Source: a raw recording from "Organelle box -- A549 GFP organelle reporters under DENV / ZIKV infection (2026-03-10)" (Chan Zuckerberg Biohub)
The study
Live A549 human lung adenocarcinoma cells, each well carrying one GFP-tagged organelle marker, were imaged in 3D every 6 h on a spinning-disk confocal, uninfected (two replicate wells) or infected with Dengue or Zika virus.

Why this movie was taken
It is one of many fields collected to compare organelle reporters across these conditions; nobody chose it for what it shows. This field is from Zika well D3 (15 fields with this marker). Left panel: GFP-tagged ACTB, a marker for the actin cytoskeleton, as a maximum projection that may not span the cells' whole depth, shown with gamma 0.7; the brightest parts can saturate. Right panel: label-free phase of the same field, one plane, reconstructed from brightfield. No channel reports which cells are infected. There are only 4 frames, at 0, 6, 12 and 18 h after the first; filming began a few hours after virus was added, dose not given. Cells can move, divide or detach unseen between frames. Scale 0.353 µm per pixel. No correction for bleaching, drift or focus was added. Fields of one well may overlap and are not independent replicates.

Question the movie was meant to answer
Do GFP-ACTB signal, cell shape or cell number change over 18 h in the Zika-infected well, and do any changes differ from uninfected or Dengue wells?

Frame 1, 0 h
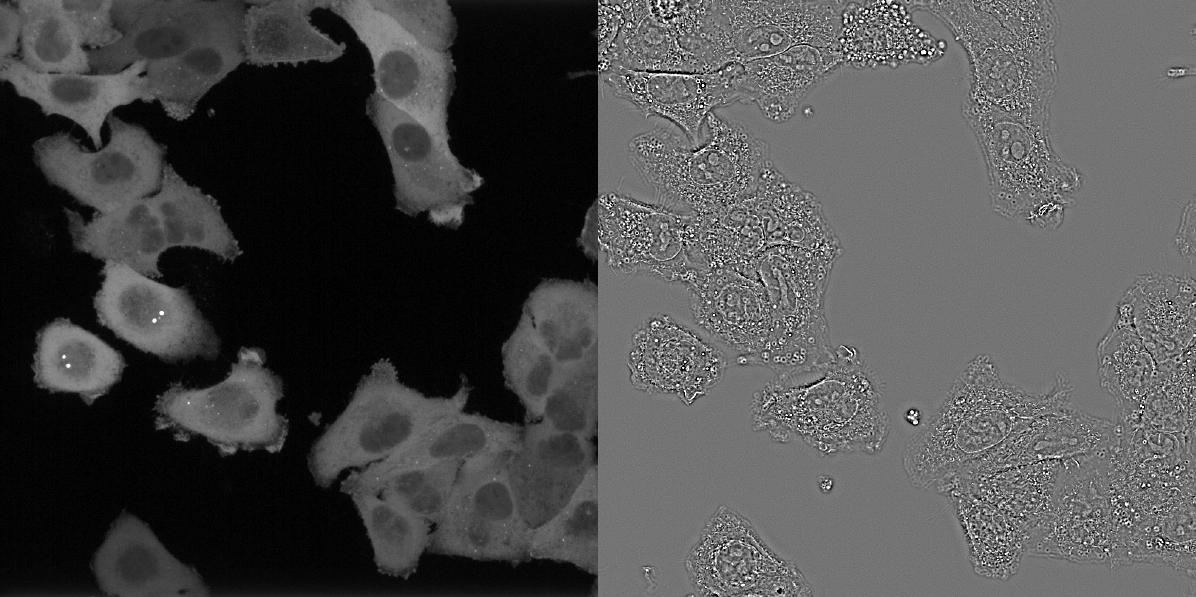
These A549 lung carcinoma cells continually exchange actin between a soluble monomer pool and filaments that push out the edge, brace the cortex and anchor the cell. GFP-ACTB reports both states, so its diffuse cytoplasmic signal is probably largely unpolymerised actin; nuclei hold less and look darker. Filaments are concentrated at margins, where several cells, most clearly the one at the lower end of the left-hand group, raise bright ruffles and short spikes. Few stress fibres stand out, though tags fused to the end of actin can interfere with its assembly (PMC10957077).

The cells form loose epithelial islands around open substrate, and phase shows them spread and attached, with nucleoli and many cytoplasmic granules. Reporter level varies: some attached cells in the left-hand group, visible in phase, carry almost no GFP-ACTB, so not all unlabelled ground there is empty. One cell at the upper edge is packed with refractile vesicles, and one region holds a cluster of lobed or multiple nuclei. Two neighbouring bright cells each carry a pair of intense puncta at the nucleus, about 3.5 µm apart, perhaps actin aggregates or centrosome-associated actin; the projection cannot place them in depth.

Zika replicates on ER membranes and, in other work, gathers F-actin around the nucleus (PMC10766649) and can kill cells. The experiment asks whether actin, shape or cell number follows. Only hours after virus addition, and without an infection marker, none of these features can be assigned to Zika.

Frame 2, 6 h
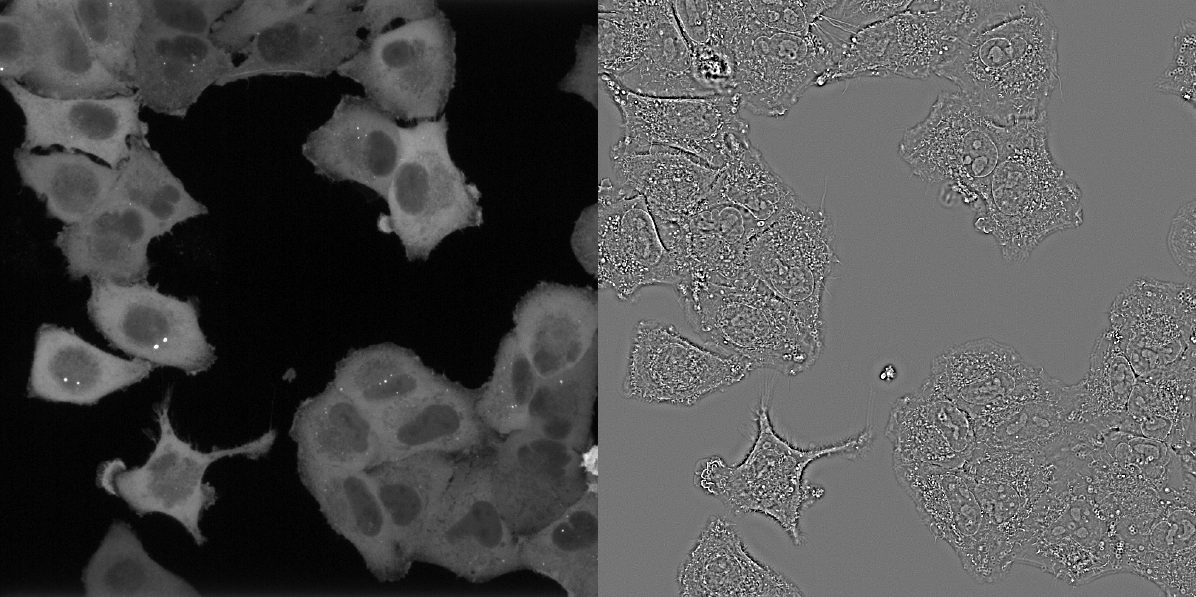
The cells stay motile and adherent, and most change looks like ordinary remodelling of edges and contacts. The cell that was ruffling is now star-shaped. Its body has moved nearly 30 µm away from its upper neighbour, bright ruffles remain on the far side, and it leaves long processes with hair-thin strands, probably retraction fibres where adhesions held while actomyosin pulled the body in. Migration explains this, though stress or infection could also cause retraction. In the upper right-hand strand the cells have changed places: the brightest one has apparently slid past a dimmer neighbour, recognisable by its two prominent nucleoli, and now leads at the free end with ruffles.

The lower right-hand island has closed its clefts and rounded its free margin, as cohesive epithelial cells do. The bright cell left of the paired-puncta neighbour has spread and touches it. Both cells still show two puncta, so these structures last or re-form over hours.

The cell packed with vesicles can no longer be recognised by them. A flattened cell of similarly low GFP-ACTB level, with a bright actin line along its free edge, lies in its place, so it may simply have spread. A refractile round body without clear GFP-ACTB of its own sits on the upper left-hand cells, possibly a detached dead cell. Widespread rounding or loss is not evident.

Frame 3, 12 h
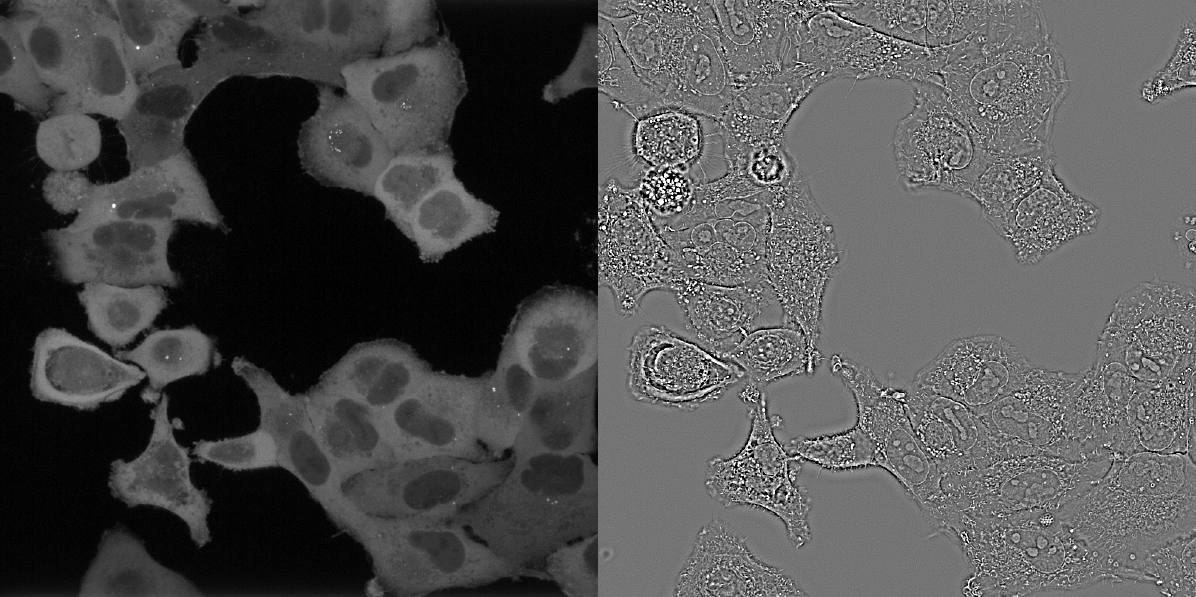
The cells are still proliferating as well as migrating. In the left-hand group a rounded cell about 22 µm across holds a dark, irregular central band that excludes GFP-ACTB, probably condensed chromosomes, while fine retraction fibres tether it to the substrate: it is in mitosis. Divisions may also have occurred unseen, since the larger paired-puncta cell has given way to two smaller neighbours, one still carrying two puncta. The bright cell at the free end of the upper right-hand strand now shows two nuclear areas split by a bright strip, either two daughters or one binucleate cell.

Below the mitotic cell, a small round cell covered in blebs may be dying, although cortical blebbing is not always lethal. The left-hand puncta cell now has a large teardrop-shaped compartment inside a bright cytoplasmic rim, with its puncta no longer evident. GFP-ACTB inside is dimmer than the rim but matches the level its nucleus had, and the interior is granular, so a distorted nucleus with crowded organelles or an engulfed cell fits at least as well as a fluid vacuole.

In several cells, especially in the lower island, an indented nucleus now borders a granule-rich zone poor in GFP-ACTB. This may be the ordinary centrosome and Golgi region; Zika replication vesicles also cluster on one side of the nucleus in A549 cells (PMC13288479). The island sends out tapered cells, undoing its rounded margin, and the star-shaped cell has lost its long lateral process and become patchy inside.

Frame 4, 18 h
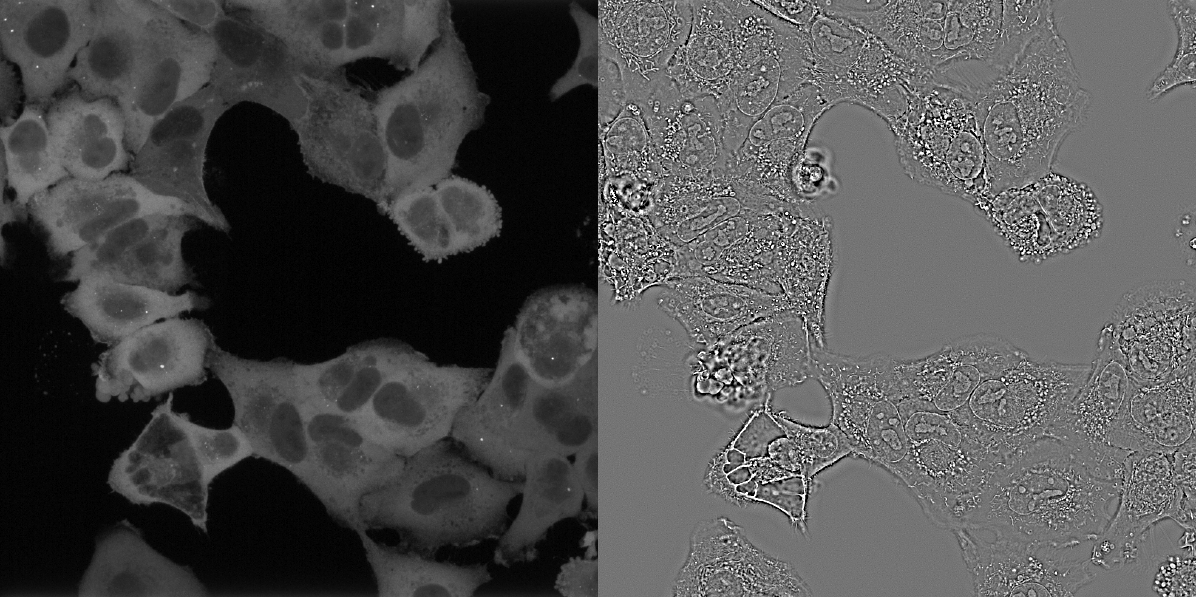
One cell has probably died, and another is vacuolating heavily. The teardrop-compartment cell is gone. Faint GFP-ACTB specks and fine strands lie within the outline it occupied, probably adhesive remnants, and beside them a refractile, GFP-positive mass of blebs lies against and over the puncta-bearing cell. A corpse pulled in from that footprint explains both, though the blebs could belong to the neighbour. The star-shaped cell is now filled with large compartments holding only about a third of the GFP-ACTB signal at its rim, squeezing its cytoplasm into thin partitions, yet it stays attached. Zika causes ER-derived vacuolation in other cells (PMC6971992), but swollen endosomes or macropinosomes could look similar, so infection remains unproven. In the cell at the lower island's upper right, the pale granular zone that its nucleus borders has broken into a mottled patchwork. A dim cell in the upper right-hand strand has also become crowded with vesicles, with patchy GFP-ACTB.

Most cells stay spread and motile. The island's tapered cells have bridged to the left-hand group. Two bright flattened cells occupy the mitotic cell's area, consistent with completed division. The small blebbing cell is no longer visible as such; a refractile body lies nearby, so it may have died. The bright upper right-hand pair has compacted into one blebby outline with two nuclei. A line between them in phase suggests two tightly apposed cells, but a binucleate cell is possible.

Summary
A549 cells cycle actin between soluble monomers and filaments that drive ruffling, brace the cortex and support adhesion and division. GFP-ACTB reports both pools. At 0 h the cells formed loose epithelial islands, with bright ruffles at some margins. By 6 h a ruffling cell had retracted into a star shape trailing probable retraction fibres, the lower island had closed its clefts, and cells in the upper right-hand strand had apparently changed places. At 12 h a rounded, tethered cell was in mitosis beside a blebbing cell, the lower island was extending tapered cells, and one bright cell held a large teardrop-shaped compartment. Several indented nuclei bordered granule-rich zones poor in GFP-ACTB. By 18 h the tapered cells had joined the left-hand group, and two flattened cells near the mitotic site were consistent with completed division. The teardrop cell was gone. Refractile blebs nearby and GFP-positive specks in its former outline suggest it died, although the blebs could belong to the surviving neighbour. The star-shaped cell had become heavily vacuolated but stayed attached. Most other cells remained spread.

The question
The movie answers the question partly. Cell shape clearly changes: retraction at 6 h, rounding and a teardrop compartment at 12 h, and severe vacuolation at 18 h. The vacuolation affects only a few cells, while migration and division explain much of the rest. GFP-ACTB redistributes at ruffles and around vacuoles. Its median level over labelled cell area falls by about 16% over 18 h. Two other fields of this well fall by 17% and 29%, two uninfected fields by about 10%, and one Dengue field hardly changes. Cell spreading, bleaching and the mix of dim and bright cells could produce such differences, so they are not evidence of infection. Labelled cells cover 43% of the field at 0 h and 58% at 18 h, with no large loss. Covered area also rises in every comparison field, and division, probable death and movement across the edge prevent a reliable net count. Large GFP-ACTB-excluding compartments also appear at 18 h in another field of this Zika well, and nothing comparable was seen in the two uninfected fields or the Dengue field. That is suggestive, but only six fields were compared, the Zika ones from one well, and no channel marks infected cells. The movie cannot attribute any change to Zika.

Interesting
1. Vacuolation becomes severe in the star-shaped cell between 12 and 18 h, leaving GFP-ACTB in thin partitions. The compartments could be ER-derived, endosomal or macropinocytic. I am confident of the vacuoles, not of their origin or any link to infection. In other work, low-dose Zika did not reduce the confluency of A549 cells with intact RIG-I over six days (PMC7349056), so frequent early death should not be assumed. Viral antigen staining, ER and endosome markers, and dextran uptake in all three conditions would test this.

2. Granule-rich zones poor in GFP-ACTB sit beside indented nuclei, and one breaks into a mottled patchwork by 18 h. Zika replication vesicles cluster on one side of the nucleus in most infected A549 cells by 24 h (PMC13288479), but similar, fainter zones occur in uninfected and Dengue fields, so the ordinary centrosome and Golgi region is a strong alternative. Confidence in the zones is good, in their identity low. Double-stranded RNA, ER and Golgi staining would decide.

3. Paired GFP-ACTB puncta lie at the nucleus in two neighbouring cells at 0 and 6 h, and spots remain in some nearby cells later. They could be centrosomal actin or reporter aggregates. Bright puncta also occur in uninfected and Dengue fields, so they are not specific to Zika. Co-staining for gamma-tubulin and phalloidin, and photobleaching to measure turnover, would separate these. Lobed or multiple nuclei are likewise present from 0 h and in uninfected fields.

